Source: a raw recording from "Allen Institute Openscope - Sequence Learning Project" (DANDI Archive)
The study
Head-fixed mice on a running wheel passively watch three 2 s greyscale natural movie clips (A, B, C) while four visual cortical areas are imaged at two depths each. Random-order sessions come before and after training on the fixed sequence A-B-C. The study asks whether cortical neurons come to predict a learned sequence, and whether this is common to several areas.

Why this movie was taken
It is one excerpt of many recordings, not chosen for what it shows; a random-order session after 3 training sessions, 53 min in. Awake male mouse 683238, 103 days old (Cux2-CreERT2;Camk2a-tTA;Ai93), running speed 0 throughout. Two-photon imaging of anteromedial visual cortex (AM), one plane 273 µm deep; GCaMP6f in upper-layer excitatory neurons brightens when a cell fires. Left: fluorescence, fixed contrast. Right: the same field as dF/F against each pixel's median in this clip, 0% black to +102% white, more smoothed; steady brightness is removed and flickering speckle is noise. 142 frames over 59.32 s, about 0.42 s apart, each averaging 4 raw frames; 1.2 µm pixels. Motion-corrected; may be rotated or mirrored. Stimuli change every 2 s from 0.8 s; grey screen starts at 10.8, 18.8, 22.8, 36.8, 54.8 and 56.8 s; the rest are clips.

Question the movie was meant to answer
Which cells, if any, change in brightness, when, and is there any relation to the clips or grey screen?

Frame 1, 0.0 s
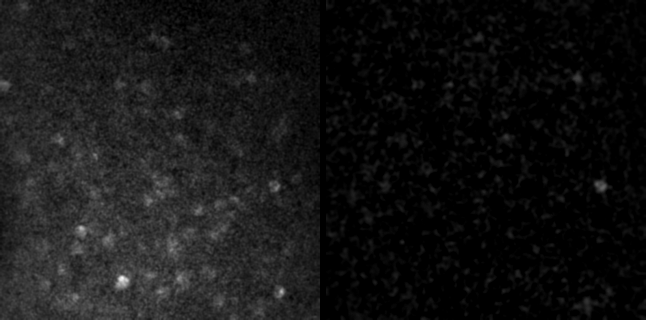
These are layer 2/3 (perhaps upper layer 4) excitatory neurons of area AM, a higher visual area that receives input from primary visual cortex and, from other work, is also shaped by feedback and arousal. When a neuron fires, calcium enters through voltage-gated channels and binds GCaMP6f, which brightens within about a tenth of a second and fades over several tenths. Each frame therefore reports recent spiking, probably missing many single spikes. Upper-layer cells usually fire sparsely, and their responses to the same clip vary. The experiment asks whether particular cells follow the clips or the grey screen, here in random order, so the next stimulus cannot be reliably predicted from the sequence.

The population is mostly quiet in this stationary mouse. Several dozen somata stand out from a diffuse haze of neuropil and out-of-focus cells, but only one is clearly above its own median in dF/F: a soma near one edge of the field, moderately raised, so it has probably fired recently. A second soma farther along that side is faintly raised, close to noise. The brightest soma is absent from dF/F; its brightness is baseline, perhaps from high expression, resting calcium or sustained firing. Clip B has already been running for 1.2 s, but a single time point cannot tie either signal to it.

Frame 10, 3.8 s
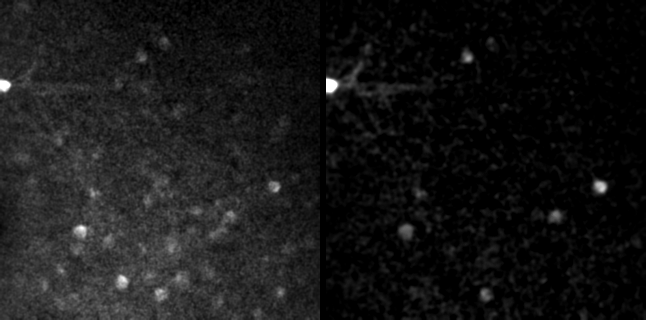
A few neurons fire one after another rather than together, and one then fires a strong burst. The population stays near baseline through most of the first presentation of clip A after 0.8 s, and the soma raised at the start has dropped out by then, as a decaying transient would. By 2.5 s, before the next change at 2.8 s, a few somata are modestly up. One of them reaches the top of the dF/F range at 2.9 s, when another soma has jumped up beside the clip change, and both are fading by 3.8 s.

At 3.8 s, about 1 s into a second presentation of clip A, a neuron cut by the field's edge jumps from weakly raised to beyond the dF/F range within one frame. Its dendrites light up too, probably because back-propagating spikes open calcium channels along them. The soma active at 0 s is up again, and two others join moderately.

These cells could be responding to particular moments in the clip, but the edge neuron did not burst when the same clip played 2 s earlier, so the response is either unreliable or spontaneous. Activity that started before 2.8 s cannot be a response to that change.

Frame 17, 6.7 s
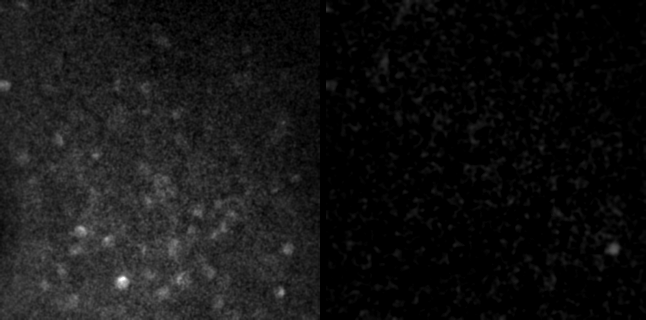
The few active neurons fall back toward baseline, and the population is almost silent late in the third clip, a presentation of clip B. The edge neuron stays beyond the dF/F range through 4.6 s, is still very bright at 5.0 s, and is only faintly raised by 5.9 s. Once back in range its signal falls by about 45% per frame, so a strong brief burst decaying from well above the range would give the same plateau; prolonged spiking is not required. Its dendrites have already lost about two thirds of their signal at 4.2 s, perhaps because thin processes clear calcium faster than the soma, although a slight focus shift could also hide them.

The soma active at 0 s drops by 4.2 s. Two others are raised at 4.6 s and peak at 5.0 s, straddling the change at 4.8 s; with 0.4 s averaging, a rise this close cannot be assigned to either clip. One soma first rises at 5.0 s and stays weakly raised to 6.7 s, the best candidate for a third-clip response, but this is one presentation. The cells do not rise together at 4.8 s.

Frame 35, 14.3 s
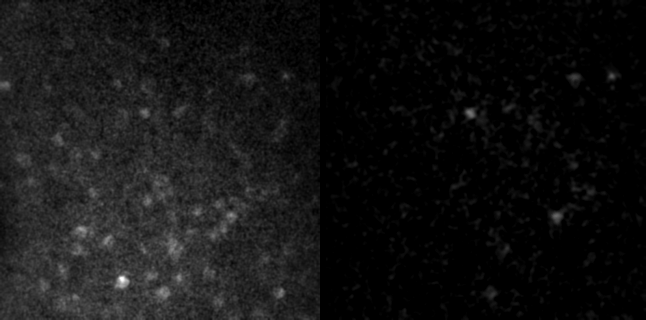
The network becomes more active, through different small groups of neurons in turn, and the edge neuron repeats its burst. It jumps beyond the dF/F range at 9.7 s with its dendrites lit, 0.9 s into clip A, the same clip and nearly the same delay as at 3.8 s. That makes it a candidate for a response to one clip moment; its decay carries over into grey. Earlier, two somata rise together at 7.6 s, 0.8 s into clip B, and fade by 9.3 s.

Two strong transients span the switch to grey at 10.8 s. One neuron bursts at 10.5-10.9 s, dips at 11.4 s and goes beyond range at 11.8 s, so it fires twice, once on each side of the switch. Another is weakly raised at 10.5-10.9 s and jumps beyond range at 11.4 s, 0.6 s into grey. Firing began before grey in both, but most of the second cell's burst came during it.

A soma that was at baseline rises from 11.8 to 12.6 s, entirely within grey, and fades after clip A starts at 12.8 s, a slow grey-related candidate. Another neuron is bright at 13.0 s, too near that onset to assign. By 14.3 s only a few somata are modestly raised.

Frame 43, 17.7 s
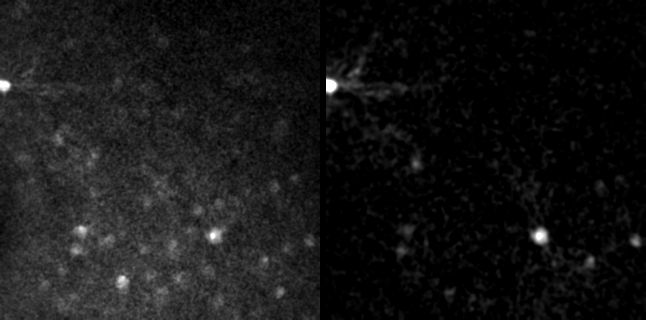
Small groups of neurons keep firing in turn, and then the edge neuron bursts again. The same cell as at 3.8 and 9.7 s goes from baseline at 17.2 s to beyond the dF/F range at 17.7 s, and its dendrites light up with it. This is 0.9 s into clip A, which was also on screen at the two earlier bursts, each about 0.9-1.0 s after onset. Three matching delays within one clip make a response to that clip moment likely, though an unreliable one, since clip A at 0.8 and 12.8 s drew no such burst. A small soma at the opposite edge also rises at both 9.7 and 17.7 s.

Other activity is less regular. One soma is already up at 14.7 s, just before the 14.8 s change. Its neighbour stays at baseline until 15.1 s, about 0.3 s into clip C, and is strongly up by 15.6 s before decaying, so its firing began within that clip. Three somata rise between 16.0 and 16.4 s, before the 16.8 s change. Two are close neighbours that fade by 17.7 s, while a third cell touching one of them fires only at 17.2 s. The remaining one dims at 17.2 s and brightens again, indicating a second burst.

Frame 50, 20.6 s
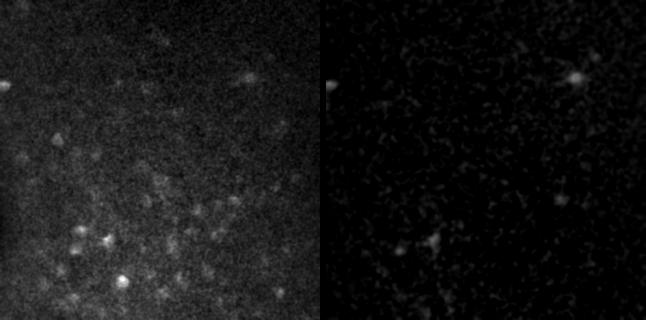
Strong activity passes from neurons driven late in clip A to a different small group around the switch to grey at 18.8 s. One neuron, already bright at 17.7 s, goes beyond the dF/F range at 18.1-18.5 s, so it peaks before grey. By 19.4 s it is only moderately raised, as if its spiking had ended.

Several somata rise in the frame at grey onset. One, at baseline at 18.5 s, is strongly up at 18.9 s, beyond range at 19.4 s and almost fully decayed by 20.6 s. A distant cell rises with it. These two fired together at 7.6 s too, within clip B, so they share timing but are not specific to grey. The steadier grey candidate is a soma that is faint at 19.8 s and clearly up by 20.6 s. It rose just as late in the grey at 10.8 s. That delay, beyond 1 s, is too slow for a prompt offset response, but it has now occurred twice.

The edge neuron stays beyond range until 19.4 s. Its dendrites dim by 18.5 s, brighten slightly at 18.9 s and vanish by 19.4 s, so it probably fired again around grey onset. They then disappear while the soma remains bright, as in its earlier bursts, which supports faster dendritic clearance over a focus shift.

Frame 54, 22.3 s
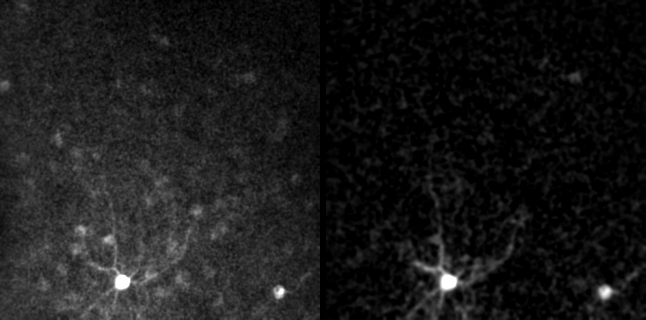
Two neurons fire together late in clip B, which began at 20.8 s, one of them in a strong burst. The soma with the brightest baseline rises moderately at 21.9 s and is beyond the dF/F range by 22.3 s. Another soma, near the field's edge, rises in the same two frames. Both start before the 22.8 s switch to grey, so grey cannot have caused them. They may share input or prefer the same clip moment, about 1.1-1.5 s in, but neither fired when clip B played from 4.8 and 6.8 s, so any preference is unreliable and coincidence remains possible.

The bursting cell's dendrites, probably mostly basal because the plane is horizontal, become clear only at 22.3 s, as back-propagating spikes would produce when firing intensifies. If this is the bright soma noted at 0 s, its high baseline did not prevent large responses.

A third neuron, already raised at 20.6 s before clip onset, peaks at 21.5 s and then fades. The soma that rose late in grey decays through the clip.

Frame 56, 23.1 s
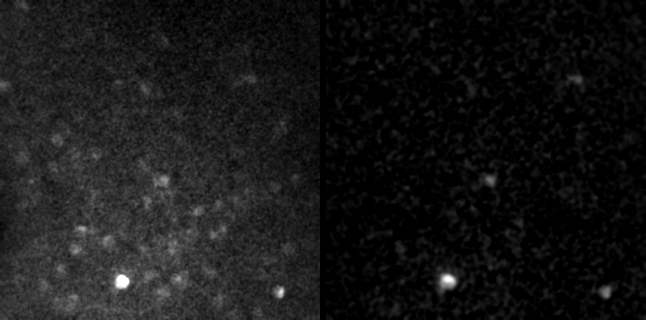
The two bursting neurons stop firing strongly before the screen turns grey, and their calcium then clears. By 22.7 s, just before the 22.8 s switch, the brightest neuron has lost about half of its dendritic signal while its soma stays close to the top of the dF/F range. By 23.1 s almost no dendritic signal remains, while the soma has lost only about a fifth. Its partner near the edge also loses its process by 22.7 s, and its soma is clearly weaker by 23.1 s. Thin dendrites have more membrane per volume, so pumps probably empty them faster. Neighbouring somata look unchanged at 22.7 s, which makes a focus shift less likely.

One soma nearer the middle of the field is near baseline at 22.7 s and moderately raised at 23.1 s, about 0.3 s after grey onset. That timing suits a grey-onset or clip-offset response, but it could be chance, and it is a different cell from those that rose during the grey at 18.8 s. The rest of the population shows no shared response to grey.

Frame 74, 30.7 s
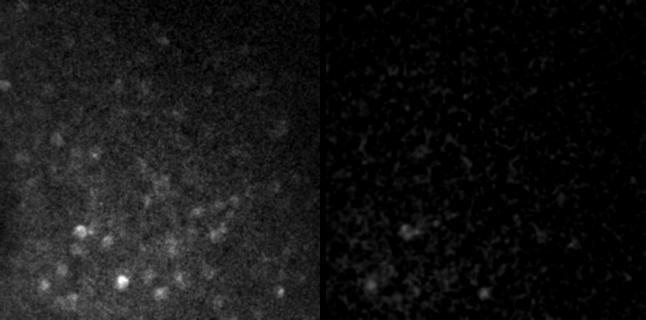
Activity passes to other small groups of neurons, and two cells repeat earlier behaviour. The soma that rose late in the greys at 10.8 and 18.8 s does so again: faint at 23.1 s, up by 23.6 s, still raised when clip B starts at 24.8 s, then fading. Its third rise within grey makes it the best grey-related cell so far; the signal left in the clip is mostly decay. The mid-field soma from 23.1 s is back at baseline by 24.0 s.

The soma that fired in clip C at 15.6 s is at baseline at 26.9 s and strongly up at 27.3-27.8 s, 0.5-1.0 s into the next clip C, so it may be tuned to that clip.

The brightest cell fires again without its earlier partner, rising at 26.1 s and peaking at 26.5 s. This is late in clip B, as at 22.3 s, so a late-clip preference is possible, but the absent partner argues against fixed shared drive.

One soma jumps up at 24.8 s, too close to the change to assign, and another is raised only at 25.7 s. A neighbour of the brightest cell peaks at 26.5 s and again at 29.4 s, showing repeated firing. Two separate somata flicker up at 30.3 s, and by 30.7 s only a few cells are weakly active.

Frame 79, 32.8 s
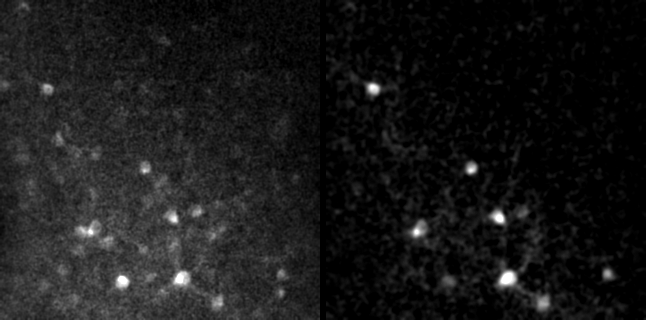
Different neurons fire in sequence through the clip that began at 30.8 s, making this one of the most active periods so far. The population is still quiet at 31.1 s. A mid-field soma rises first, by 31.6 s. By 32.0 s it is brighter and a second soma nearby has risen sharply, along with a cell at the field's edge. The first two are strongest at 32.4 s and dimmer by 32.8 s, while the edge cell has almost cleared. A soma near the opposite edge is weak at 32.0 s and peaks at 32.4 s. Such staggered onsets could arise if cells prefer different clip moments, although spontaneous firing could also be staggered.

At 32.8 s a new neuron bursts beyond the dF/F range with faint dendrites, and a soma close to it and an adjacent pair also rise. This shared rise straddles the next clip change, so it could be late-clip or onset activity. Another soma, strong now, was already up at 32.4 s, so the change did not start its firing. The neuron with the brightest baseline is only faintly raised.

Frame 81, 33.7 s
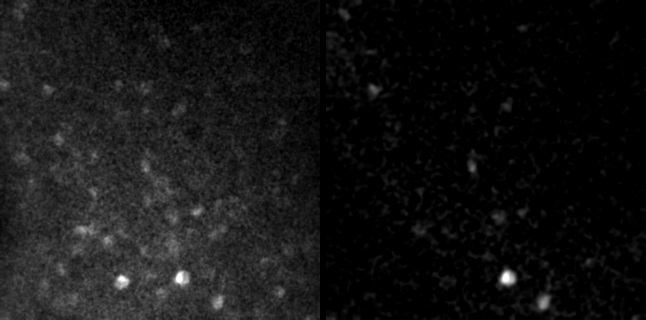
The network quiets again early in the clip that began at 32.8 s: most neurons stop firing and clear their calcium, while one holds a longer burst. The adjacent pair and the mid-field soma that were bright at 32.8 s are much weaker by 33.2 s and almost gone by 33.7 s, and the cell near the field's edge is already lost at 33.2 s. Decay this early favours spiking mainly at the end of the previous clip over a response to the new one, though frame averaging leaves some doubt. Another soma stays bright through 33.2 s before dropping sharply.

The bursting neuron stays beyond the dF/F range at 33.2 s and is only slightly dimmer at 33.7 s, so it probably kept spiking into the new clip. Its dendrites fade first, as in earlier bursts. The soma close to it remains moderately raised, possibly through shared input. No new cell is clearly recruited, and the neuron with the brightest baseline has cleared by 33.7 s.

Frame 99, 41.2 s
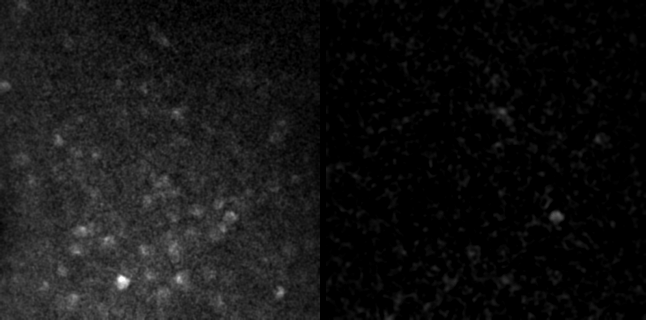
The network settles into sparse firing, with only a few neurons active at any moment. The strong burst from 33.7 s is over: its soma is almost at baseline by 34.9 s, although the same cell is weakly raised again at 37.0 s. A corner neuron peaks at 34.1 s and then fades. A more central one jumps up at 35.3 s, 0.5 s into clip B, and peaks at 35.8 s. It also rose modestly 0.8 s into clip B at 7.6 s, so it may follow that clip.

Around the switch to grey at 36.8 s, two cells differ in timing. A neuron at the field's edge is faintly raised by 36.6 s, strongly up at 37.0-37.4 s and nearly cleared by 38.7 s, so its firing could have started late in the clip. Another soma has a small transient at 35.8 s that is over by 36.6 s, then climbs through grey to a strong peak at 38.3 s, so its main firing belongs to grey. The soma that rose in the three earlier greys rises again, but only weakly, at 38.3-38.7 s.

One soma is raised at 40.0 s. Another is weakly raised at 40.8-41.2 s, starting at the stimulus change itself, so it is a poor onset candidate. The brightest-baseline neuron stays out of dF/F.

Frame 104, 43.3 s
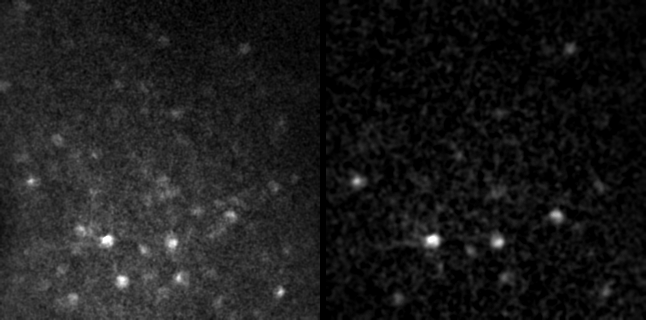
Strong firing passes between three nearby neurons, a staggered sequence rather than a shared burst. The first is moderately raised at 41.7 s, beyond the dF/F range at 42.1 s and already fading at 42.5 s, when a close neighbour reaches its own peak. Both fire late in the clip that began at 40.8 s, so they may prefer successive clip moments, though chance or local connections could also stagger them. The neighbour decays only slowly through 43.3 s, suggesting a longer burst.

The third cell is quiet at 42.9 s and beyond range with faint processes at 43.3 s, about 0.5 s after the 42.8 s change, making it the best candidate here for an early response to the new clip. A soma near the edge appears at 42.9 s and brightens, too near the change to assign.

The onset candidate from 41.2 s is back at baseline by 41.7 s. It is strong again at 43.3 s but was already faintly raised at 42.5 s, so the second change did not start its firing.

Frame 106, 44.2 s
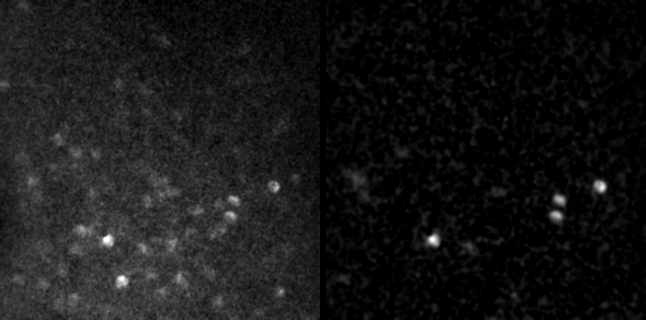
Activity moves to new neurons in the middle of the clip that began at 42.8 s. The neuron that burst at 43.3 s is stronger at 43.8 s, so it probably kept spiking. By 44.2 s it is dimmer and its processes are no longer visible, repeating the faster fading of dendrites.

Two other neurons join in turn. One, next to an already active soma, is near baseline at 43.3 s but bright by 43.8 s, while its neighbour stays raised throughout. Another farther toward the edge is only faint until 43.8 s, then strongly up at 44.2 s. These rises, about 0.6-1.4 s after clip onset and before the 44.8 s change, are too staggered for a shared onset response. They could reflect preferences for different moments of clip B, but neither cell rose like this in the six earlier full presentations of that clip, so the response would have to be very unreliable, and spontaneous firing is as likely.

Meanwhile, several cells active at 43.3 s fall quiet: one soma near the burst is faint by 43.8 s and gone by 44.2 s, and two distant ones also fade, so overall activity has not spread.

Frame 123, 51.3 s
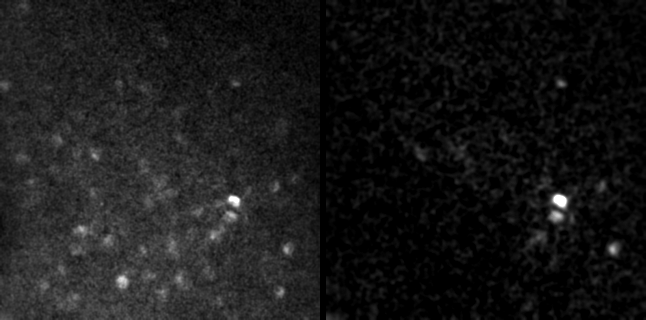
The network falls almost silent after the 44.8 s clip change, then different neurons fire again over several seconds. By 45.4 s three of the four cells active at 44.2 s are near baseline and the fourth is only weakly raised. The neuron that burst at 43.3-44.2 s rises again at 46.3 s and is beyond the dF/F range at 46.7 s, dendrites included, then decays to faint by 48.8 s. This burst comes late in clip C, whereas the last began early in clip B, so a single clip moment does not explain both. The soma that fired in clip C at 15.6 and 27.3 s shows only a trace at 45.4 s and nothing in the next clip C, so its response is unreliable.

At 47.5 s, about 0.7 s into clip A, a distant neuron reaches the top of the range and two others rise sharply; all are decaying by 48.0 s and most are gone by 50.1 s.

The adjacent pair active at 44.2 s now separates: one member is raised at 50.1 s, before the 50.8 s change, while its neighbour is at baseline, rises at 50.9 s and is beyond range at 51.3 s. Shared drive is therefore inconsistent. The neighbour and two newly raised somata are possible onset responders, though firing could have begun before the change.

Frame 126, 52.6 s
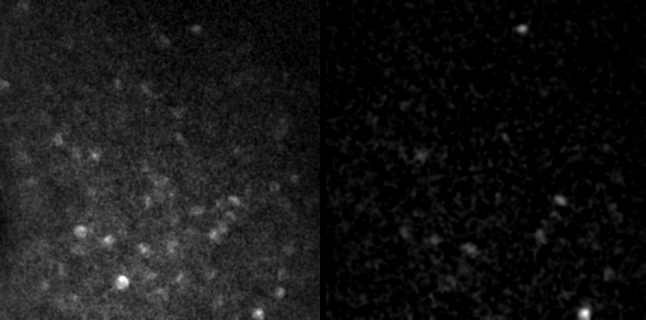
Activity passes through successive small groups of neurons during clip B, which began at 50.8 s, and most cells then fall quiet. At 51.7 s, about 0.9 s into the clip, three separated neurons rise within one frame. Two go beyond the dF/F range, one of them close to the already active pair, and a third near the field's edge is strongly raised. The one close to the pair had already fired at 50.5 s, before the clip, so this is its second burst. They may share a preferred clip moment, but coincidence is not excluded. The cell that rose in clip B at 7.6 and 35.3 s is modestly up in the same frame. The bursts were probably brief: the edge cell is near baseline by 52.2 s, and the other two are faint by 52.6 s.

The pair's brighter member stays beyond range at 51.7 s and is weak by 52.6 s, while its neighbour fades in parallel. The two other somata raised at 51.3 s clear even sooner.

A distant soma appears at 52.2 s and persists. Another, at the field's edge, is faint then and very bright at 52.6 s, so its firing began before the 52.8 s change.

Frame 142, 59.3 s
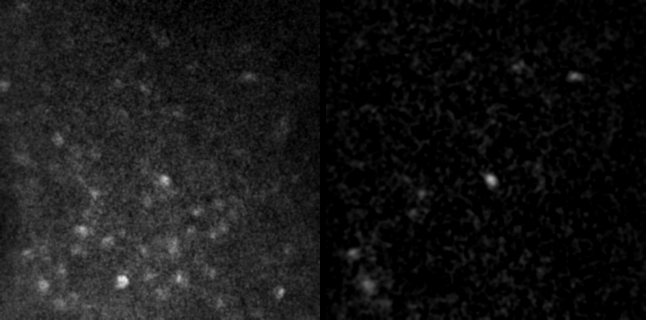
The network fires strongly during the last clip C before grey, falls mostly quiet, then produces a strong burst with no clip on screen. The soma near the edge that fired in clip C at 15.6 and 27.3 s is barely raised at 53.0 s and far beyond range at 53.4 s, its third strong response in five presentations of that clip and none in any other. A mid-field neuron peaks at 54.3 s, and the brightest-baseline cell is moderately raised. A neuron weakly raised since 52.6 s bursts at 54.7 s with a dendrite visible, just before grey. By 56.0 s these bursts have largely cleared.

During grey, another mid-field neuron, the one modestly raised in grey at 23.1 s, is up at 57.2 s, beyond the dF/F range at 57.6-58.1 s and dimmer at 59.3 s. The second grey period presumably brought no visible change, so this burst was probably internally driven or a long-delayed response. The soma that rose in four earlier greys is silent through the first of these and rises at 57.6 s in the second.

At 59.3 s two corner somata are raised, about 0.5 s into the next clip A, so they are possible onset responders. Across the minute, firing stays sparse and passes between cells; a few cells follow a clip or grey, but no population-wide response appears.

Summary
Upper-layer excitatory neurons in AM combine visual, feedback and state-related input. Spikes admit calcium, which GCaMP6f reports as a brightening that outlasts the firing. In this stationary mouse, firing stayed sparse and passed between small groups of cells. After a quiet start, a neuron at the field's edge burst at 3.8, 9.7 and 17.7 s, each time about 0.9-1.0 s into clip A and with its dendrites lit. Another soma fired strongly in clip C at 15.6, 27.3 and 53.4 s, and one rose late in most grey periods (12.6, 20.6, 23.6, 38.7 and 57.6 s). Strong bursts also spanned the grey onset at 10.8 s and came late in clip B at 22.3 s. The cells were mostly quiet at 30.7 s, then fired in staggered order from 31.6 to 32.8 s and from 41.7 to 44.2 s. Nearly all fell silent by 45.4 s, and more groups were active from 46.3 to 54.7 s. During the final grey, one neuron burst from 57.6 s. No population-wide wave appeared.

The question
The movie answers this partly. Scattered individual neurons brighten briefly, with no consistent shared response to clip changes or grey. A few are linked to a stimulus. The clip C soma, near one edge, responded about 0.5-0.8 s into three of five C presentations and to nothing else; in the same field a day earlier and five days later it again fired mainly in clip C. A central soma rose 0.5-0.9 s into three of eight B clips (7.6, 35.3, 51.7 s), and a day earlier in most B clips, but it also fired in grey at 55.5 s. The edge neuron's three bursts all fell in clip A, out of ten full presentations, and this did not recur on the other days, so it is weaker. One soma rose in five of six grey periods and in no clip, usually 0.7-1.5 s after grey onset. These cells were picked from about 60, so the unreplicated links need more trials. Most other firing has no consistent relation to the stimuli. Such unreliable but well-timed responses fit V1, where movie episodes keep their timing while their gain varies [PMC8397750]. One random-order minute cannot test learned prediction.

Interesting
1. Dendritic signal fades before somatic signal (4.2, 10.1, 19.4 and 22.7 s). Dendrites lose half or more of their signal per frame, somata about 20-45%. Thin processes may clear calcium faster, or spikes may stop invading them. I am confident of the pattern, not the cause. Faster, higher-magnification imaging of soma and dendrite would test this.

2. Neighbouring cells are only sometimes co-active, while distant ones can be. An adjacent pair was active together at 44.2 s but its members differed at 50.1 s; two cells about 60 µm apart fired together at 7.6 and 18.9 s, under different stimuli. They may share some input while differing in tuning; the reason is a guess. Noise correlations over repeated clips, with neuropil correction, or paired recordings would test it.

3. One soma rises slowly and late in grey, and a mid-field neuron fired only in grey (23.1 s, then a burst at 57.6-58.1 s), while the mouse was still. Such delays suggest internal drive, adaptation or a slow offset response rather than a prompt luminance response. I am fairly confident of the association in this minute, but not of its source. Pupil recording and long grey periods, with feedback silenced in some, would help.

